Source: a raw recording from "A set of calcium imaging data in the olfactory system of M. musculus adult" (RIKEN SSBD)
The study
The authors use in vivo two-photon GCaMP imaging of sensory neuron cell bodies, their axon terminals in olfactory bulb glomeruli, and mitral/tufted cells in mice, and compare activity during nasal airflow and during odors at several dilutions.

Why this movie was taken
It is one trial of a series, with a stimulus labelled as an increase in nasal airflow (rates unknown); the record also describes a benzaldehyde 1:2000 trial. The tissue is olfactory bulb glomeruli, with mitral/tufted cell dendrites inferred as the labelled structures. GCaMP (variant not recorded) brightens when calcium rises. Artificial sniffing, one cycle per 0.6 s, is inferred. Both panels show the same 505 x 24 µm strip. Top: fluorescence in gray. Bottom: dF/F against the mean of 36-41 s; black no change, red +30%, yellow +80%, white +150% or more, blue -25%, cyan -50%. There are 253 frames, 0.111 s apart, each the mean of 3 scans, covering 36.0-63.9 s of a 70 s recording. Stimulus times are not recorded; onset near 43 s is inferred from other sampled trials, and the end is unknown. The dF/F panel is blurred (4 µm), detector offset is not subtracted, and motion and bleaching are uncorrected, so movement or drift can mimic signal. The recording was not chosen for its content and may be uneventful.

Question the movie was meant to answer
Does calcium signal in the strip change when nasal airflow is increased, and if so where, when and in which direction?

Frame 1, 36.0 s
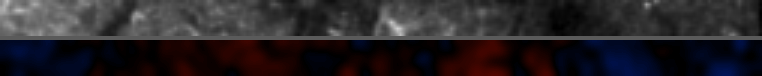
Mitral and tufted cells are probably what we see here: their apical dendrites branch into tufts inside glomeruli, each of which gathers axons from sensory neurons expressing one odorant receptor. Those axons release glutamate onto the tufts, while periglomerular and short-axon cells inhibit both the terminals and the tufts. GCaMP reports the resulting dendritic calcium. In other work, many olfactory sensory neurons also respond to the pressure of moving air, so airflow alone can drive glomeruli at each sniff, and stronger flow may excite some while lateral inhibition quiets others. This trial asks which way these glomeruli go when flow rises.

At present the tissue is in its pre-stimulus state. Finely textured, moderately bright neuropil, with a few brighter spots that may be thick dendrites or cell bodies, is interrupted by darker gaps, probably glomerular borders or blood vessels crossing the plane. Calcium signal sits slightly above the baseline mean in some stretches of neuropil and slightly below it in others, with no strongly active glomerulus. These weak, opposing departures could reflect different phases of sniff-locked input, but a single frame cannot separate that from noise or small tissue movement, so they are the background any airflow response must exceed.

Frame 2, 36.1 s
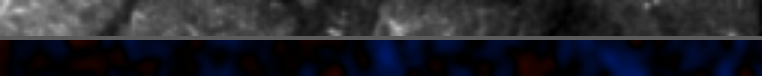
The glomeruli are still in their resting state, and no response has begun. The two stretches of neuropil that sat about 3% above baseline have fallen to 1-3% below it within 0.11 s, while the neuropil near one end of the strip stays weakly below baseline. Random noise is an unlikely cause, because neuropil tens of micrometres apart falls together within each stretch. Shared sniff-locked input ebbing between inhalations could do this, since a loss of a few percent asks only for partial GCaMP decay. A slight focus shift as the brain pulses could also do it. The bright spots that may be dendrites or cell bodies hold their positions, which argues against a large sideways movement but not against axial motion.

The earlier elevation therefore gives no evidence of glomeruli with sustained higher activity. Swings this small from one frame to the next belong to the background; an airflow response would have to be larger or persist across several sniff cycles.

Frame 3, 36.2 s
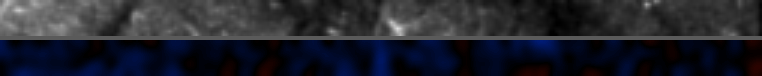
The glomeruli remain at rest, with no airflow response, and their small departures from baseline have only changed places. Neuropil toward one end of the strip, weakly below baseline a frame ago, has mostly recovered, so that deficit was not a lasting suppression. The brighter neuropil at the opposite end has instead slipped slightly below baseline, and its raw fluorescence is a little dimmer too. Falling calcium between sniffs could contribute to this shallow dip, but sniff-locked input would have to make it recur about every 0.6 s, and three frames cover less than one cycle.

One narrow deficit of about 5-10% does persist, beside the brightest probable dendrite or cell body. The neuropil just beyond it is also low, by about 3%, so this edge is probably losing calcium along with the rest of its glomerulus. A slight displacement of the tissue could exaggerate the loss at so bright an edge, while inhibition confined to so thin a strip is less likely.

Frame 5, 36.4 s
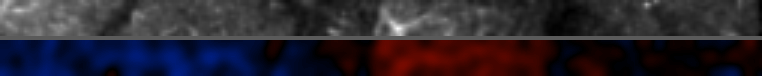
One glomerulus has probably just been excited, well before the inferred airflow increase. Over two frames (about 0.2 s), calcium signal rises through a block of neuropil roughly 120 µm long, first patchily and then almost uniformly, from about 3% below baseline to about 10% above it. The block runs from the bright probable dendrite to the dark gap, a size and sharp border expected if tufts sharing one glomerulus receive common sensory input. The bright structures barely move, so sideways motion is unlikely to explain it, though a focus shift is not excluded.

Across the dark gap at the other end of the block, signal only returns to about baseline, while the neuropil domains on the dendrite's far side sink further, to about 6-8% below it. They may be in the falling phase of their own sniff cycle; lateral inhibition is possible but untested. Recurrence about every 0.6 s would support sniff-locked drive. The narrow deficit beside the dendrite has vanished along with the block's own dip, so it was not lasting.

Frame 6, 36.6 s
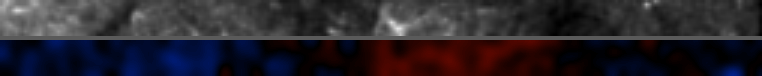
The excited glomerulus has passed its peak and its calcium is starting to fall. Signal across the roughly 120 µm block has weakened within 0.11 s, from about +10% to +8%, and remains above baseline almost throughout, with the same borders at the bright probable dendrite and the dark gap. Tufts that have lost their excitatory drive while calcium is cleared and GCaMP releases it would fade this way. The persistence and fixed borders make random noise a weaker explanation, although a slow focus shift could still look similar.

Neuropil on the dendrite's far side partly recovers toward baseline as the block declines. These glomeruli may receive sniff-driven input at different phases, or inhibition from the active glomerulus may be easing; one rise and partial fall cannot decide. Across the dark gap, faint patches above baseline have mostly gone, so no excitation has spread there. A second rise in the block near 36.9-37.0 s would favour sniff-locked input.

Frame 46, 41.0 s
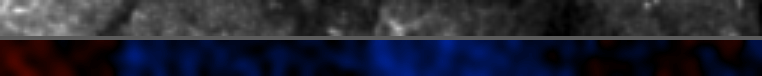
The strip is still in its resting state, and its glomeruli are cycling weakly with each 0.6 s sniff. Since 36.6 s, the block between the bright probable dendrite and the dark gap has risen and fallen by roughly 6-11% in nearly every cycle, with peaks near 37.1, 37.7, 38.3, 38.9, 39.4, 40.0 and 40.7 s. The rise at 36.4 s was therefore one of the larger members of a regular series, as sniff-locked sensory input predicts. In the last cycle the same swing rides on a lower level, from about 9% below baseline to just under it, so slower changes in tonic input, or in focus, add to the rhythm. In other mice, sensory axons and bulb output neurons lock to the sniff rhythm even without odor (PMC7378796).

Neighbouring domains keep different times. The domain across the dark gap peaks with the block or a frame earlier, whereas the end domain behind the oblique gap peaks about 0.2 s after the block and is elevated now. The domain between the oblique gap and the dendrite follows no clear cycle and instead swells to about +7-10% near 38.4 and 39.7 s. Fixed borders and opposite timing argue for separate glomeruli with their own inputs, and against one focus shift moving the whole strip.

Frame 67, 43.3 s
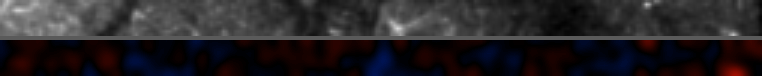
The glomeruli are still cycling weakly around rest, and at the inferred onset of increased airflow none shows a sustained response. The domain behind the oblique gap, elevated at 41.0 s, rises again near 41.5 s, only to baseline near 42.1 s, and to about +10% at 42.6 s, at intervals close to 0.6 s but with variable height. It then sinks slightly below baseline by 43.0-43.1 s and recovers. This recurrence supports sniff-timed input to its tufts. A rhythmic focus shift would be expected to modulate the neighbouring middle domain as well, but that domain instead stays about 4-9% below baseline for most of the interval with little 0.6 s rhythm.

The glomerulus beside the bright probable dendrite peaks at about +5% near 42.5 s and climbs from 42.9 s to another shallow peak of about +6% at 43.1 s, and is near baseline by 43.3 s. It peaks while the end domain is low, consistent with different input phases. Because its rise is no larger than at 36.4 s, it cannot be credited to stronger airflow. The small elevation left at the far end sits by a bright structure, where slight movement could produce it.

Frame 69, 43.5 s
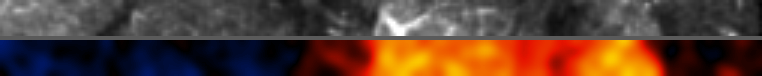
Two neighbouring glomeruli have just been strongly excited, the first change clearly beyond the resting cycles. The block beside the bright probable dendrite and the domain across the dark gap rise together, averaging about +22-26% within 0.11 s and about +55% by 43.5 s, with the most active patches near +70%. Both also brighten in raw fluorescence while structures hold their positions, so a focus shift cannot easily explain this. The branched bright structure brightens too, supporting its identity as a calcium-responsive dendrite.

The abrupt rise fits synchronous sensory input triggering calcium entry into the tufts. Timing near the inferred onset suggests that stronger airflow recruited mechanosensitive sensory axons, though one sniff cannot establish that. The weaker rise between the two peaks may be a border region or out-of-focus light.

The response is selective: beyond a sharp border, the farthest neuropil stays near baseline, while domains on the dendrite's far side sit only about 4% below it. Lateral inhibition could contribute, but similar dips occurred at rest.

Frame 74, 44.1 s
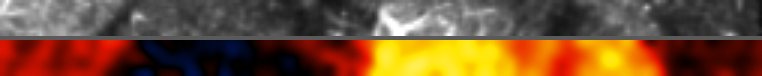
The two excited glomeruli are now being driven a second time, so the response is more than a single burst. The block beside the bright probable dendrite peaks near +85% at 43.7-43.8 s, sags to about +70% by 44.0 s and rises again at 44.1 s. The domain across the dark gap peaks slightly earlier, near +70% at 43.6 s, falls further, to about +43%, then rebounds to about +63%. A second rise about one sniff cycle after the first suggests sniff-timed input. The shallower decay in the block probably means that its input lasts longer or calcium clears more slowly there.

The end domain behind the oblique gap is recruited later: it turns from slightly below baseline to about +30% by 43.9-44.0 s, then starts to fall as the other two rise. Its raw signal brightens too, and this late phase fits the staggered inputs seen at rest, now apparently stronger. Its earlier dip was therefore not lasting suppression. The middle domain stays near or slightly below baseline, with no clear inhibition.

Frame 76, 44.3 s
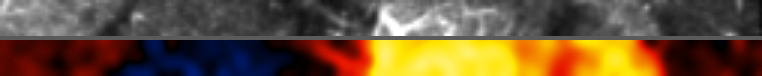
The two excited glomeruli have reached their second peak, so the enhanced input is now holding their calcium high across a second sniff-length cycle. The block beside the bright probable dendrite levels off at about +90-93% by 44.2-44.3 s, a little above its first peak, while the domain across the dark gap recovers to roughly +70%. New input is probably arriving before the calcium from the first burst has cleared.

The end domain behind the oblique gap does the opposite, falling from about +20% to near +10%, mostly within 0.11 s. That keeps it out of phase with the block, as at rest.

The middle domain slips more broadly below baseline, though only by about 5%. A similar dip accompanied the first rise, and dips of this size occurred at rest, so neither lateral inhibition nor ebbing input can be inferred from it.

An oblique process just outside the block stays elevated along its length, probably a neurite of the excited cells.

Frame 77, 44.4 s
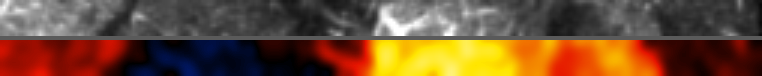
The end domain behind the oblique gap is being excited a second time, just as the two strongly driven glomeruli begin to relax. Its signal roughly doubles across the whole domain in 0.11 s, from about +10% to +20%, and its neuropil brightens slightly while structures hold their positions. This rise begins about 0.6 s after the previous one and again follows the other glomeruli, which strengthens the case for sniff-timed input at a later phase. Its sensory axons may be recruited later in each inhalation, but the movie cannot show why. In other work, glutamate input to different glomeruli varied in its latency after inhalation (PMC8059884).

The domain across the dark gap drops from about +70% to +53%, as it did after its first peak, while the block beside the bright probable dendrite eases only from about +93% to +85%. The domain therefore begins to relax first. Repetition of this difference supports briefer or earlier input, or faster calcium clearance, in the domain.

The middle domain remains weakly below baseline with only slight recovery, so inhibition there is still unproven.

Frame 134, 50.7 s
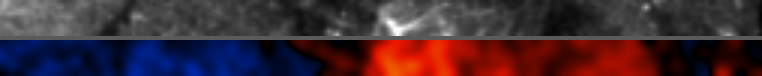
The response has declined but not ended: the two strongly driven glomeruli stay above baseline through a whole sniff cycle. Successive peaks in the block beside the bright probable dendrite shrink quickly, from about +93% to +66% by 45.4 s and +51% by 46.1 s, then more slowly, to about +33-36% now, with troughs near +19%. The domain across the dark gap now swings between about +9% and +24%. Both are lowest near 50.5-50.6 s and recover by 50.7 s, and the 0.6 s ripple runs through the whole decline, so sniff-timed drive continues at reduced strength. Adapting sensory axons or presynaptic inhibition could explain this. A partial fall in airflow is also possible.

The end domain behind the oblique gap loses its response much faster: its peaks shrink from +20% to about +9% by 45.1 s and +6% by 45.8 s. It now climbs only to near baseline as the block ebbs, keeping its opposite phase, then sinks again. The middle domain falls to about 9% below baseline by 44.6-44.7 s and stays about 7-13% below it, so its deficit is no longer just a resting-sized dip. Lateral inhibition or lost tonic input is possible. In other work, suppressed mitral/tufted calcium was nearly always accompanied by reduced glutamate input (PMC8059884), which favours lost input. The strip's fine texture matches its resting pattern less well from 45 to 50 s, so a slight focus shift may contribute.

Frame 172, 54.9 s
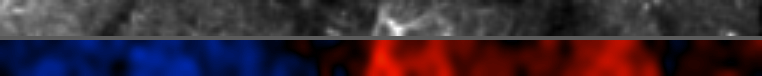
The glomerular response has settled into a weak, still rhythmic state. Over four seconds, calcium in the block beside the bright probable dendrite eases only from about +19-36% to +10-27%, while the domain across the dark gap keeps swinging between roughly +4% and +21%. Both are high at 54.4-54.5 s, lowest near 54.7-54.8 s and rising again by 54.9 s, so their sniff-timed drive continues. Slower decline after the early fall fits sensory adaptation or presynaptic inhibition reaching a plateau. Continued sniff swings of about 15-18%, larger than at rest, suggest that airflow is still raised.

The strongest remaining signal in the block is concentrated in about 50 µm around the branching dendrite. Calcium may persist longer there, but a small focus shift at these bright branches could also contribute.

The end domain still comes closest to baseline when the other two ebb, preserving its opposite phase. The middle domain stays about 8-10% below baseline without deepening, which weakens steady bleaching as the explanation. The fine texture has moved back toward its resting pattern while the deficit persists, which also weakens a focus shift and leaves inhibition or lost tonic input as likelier.

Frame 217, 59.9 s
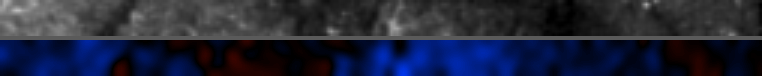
The airflow response has ended, and the driven glomeruli have reversed to below their resting level. The last driven sniff peak in the block beside the bright probable dendrite comes at 55.6-55.7 s, at about +14%. The next one, due near 56.3 s, is missing: the block crosses baseline at about 56.0 s and is about 11% below it by 56.6 s. The domain across the dark gap reaches baseline at the same time. A loss within one sniff, after seconds of slow decline, suggests that the drive was withdrawn, probably as airflow returned to normal. Through the latest sniff cycle the block stays about 12-16% below baseline and the domain across the gap about 3-8% below, with much smaller swings in the block than at rest. Adapted sensory axons would leave the tufts with less input at each sniff, and lingering inhibition could add to this. The dendrite's branches dim in place, as falling calcium predicts, but its core stays near baseline between deficits on either side, so slight displacement or bleaching may contribute.

The middle domain begins to recover from about 56.3 s, as the block falls, and is near baseline by now. This links its earlier deficit to the response, favouring lateral inhibition or altered tonic input.

Weak cycling remains: the end domain behind the oblique gap is slightly elevated at 59.4-59.5 s and falls as the domain across the dark gap rises toward baseline, preserving their opposite phases.

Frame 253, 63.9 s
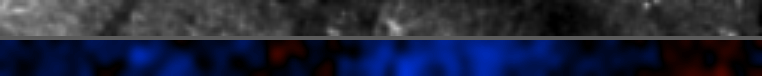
The driven glomerulus beside the bright probable dendrite has not recovered: four seconds on, its calcium signal stays about 11-15% below baseline through a whole sniff cycle, with little modulation. Reduced sensory input after adaptation, or lasting inhibition, could hold its tufts there. A small focus shift could also contribute, but near-baseline neuropil elsewhere argues against uniform bleaching.

The farthest domain, unresponsive until now, has had a brief swell of its own: its whole length, up to the border with the domain across the dark gap, rises to about +8-11% at 61.5-62.0 s and subsides by 62.8 s. The other domains do not share it, so spontaneous input to a separate glomerulus is more likely than a focus shift. Its weak elevation now includes a shifting bright structure, so movement may explain part of that.

The other strongly driven domain, across the dark gap, still cycles: it is near baseline at 63.3-63.5 s and about 5-6% below it by 63.6-63.8 s. The end domain behind the oblique gap climbs as it falls, just reaching baseline at 63.8 s before sinking again, so sniff-timed input in opposite phases probably continues. The middle domain remains slightly below baseline.

Overall, two neighbouring glomeruli rose strongly near the inferred airflow onset, the end domain rose later and more briefly, and the middle domain dipped. One trial with unrecorded stimulus times cannot prove that airflow caused this.

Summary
Mitral and tufted cells, the probable labelled cells, receive glutamate from sensory axons in glomeruli, and GCaMP reports the calcium that follows. At rest (36-43 s), three of the glomerular domains cycled by a few percent with each 0.6 s sniff, at different phases. From about 43.4 s, the block beside the bright dendrite and the domain across the dark gap were excited together, reaching about +93% and +70%. The end domain behind the oblique gap rose about 0.2 s later in the cycle, to about +30% at 43.9-44.0 s, and its response shrank to near resting size within about three sniffs. The middle domain dipped by about 10% from 44.6 s. The block fell to a lower, slowly declining plateau with a ripple at every sniff. Its last driven peak came at about 55.7 s; it crossed baseline near 56.0 s and lay 11-16% below it to the end. Early decline with continued ripple fits sensory adaptation or presynaptic inhibition acting on sniff-timed drive. The loss within one sniff suggests that the drive was withdrawn, probably as airflow returned to normal, rather than adapting away.

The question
Yes for a change, but only partly for its cause. Calcium signal clearly changes, and its onset matches the inferred airflow increase. Two neighbouring glomeruli rise strongly from 43.4 s, stay elevated until about 55.8 s, and then fall; the block ends 11-15% below baseline. The end domain rises briefly (43.8-45 s). The middle domain falls weakly from 44.6 to about 56 s. The farthest domain does not respond to the onset, though it swells briefly by about 10% near 61.5-62 s. The strong rises brighten raw fluorescence in place and far exceed the resting swings, so movement is an unlikely cause; the small decreases are less certain. In the benzaldehyde trial of the same strip, the middle and farthest domains also rise strongly (mean over +140% and about +100%), so the pattern here is not that odor's. There too, the signal rises at about 43.4 s, and two domains drop at about 55.2-55.7 s, which supports a stimulus of about 12 s. Stimulus times are unrecorded and this is one trial, so airflow remains the likely, not proven, cause.

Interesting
1. *Glomeruli keep their sniff phase when the drive rises.* The end domain peaks about 0.22 s after the block, and the domain across the gap about 0.07 s before it. These intervals are nearly the same at rest and during the response, while the block's rhythm doubles in size. In other work, glutamate input differed in latency between glomeruli (PMC8059884), which favours receptor-specific sensory timing over delayed inhibition. Sure of the phases, unsure of the cause. Record the sniff pump and axon terminals together, and vary flow and sniff rate.

2. *The block undershoots after the response.* It stays below baseline from about 56.2 s to the end, longer than GCaMP decay should last, and its sniff rhythm falls to less than half its resting size while the end domain's does not. Adapted axons fit both facts; lasting inhibition or an intrinsic hyperpolarizing current could add. In the benzaldehyde trial, strongly driven domains (end, middle and block) also undershoot. Fairly sure of the drop; focus shift or local bleaching remains possible. Repeat with a static red reference, imaging axon terminals, then block GABA-B receptors.

3. *Responses adapt at different rates.* The end domain loses its response within about three sniffs, while the block and the domain across the gap keep a plateau for 12 s. Between early sniffs, the domain across the gap also falls further than the block. Adaptation of different receptors, presynaptic inhibition or calcium clearance could differ. Fairly sure of the difference. Compare glutamate-sensor and calcium imaging in the same glomeruli.

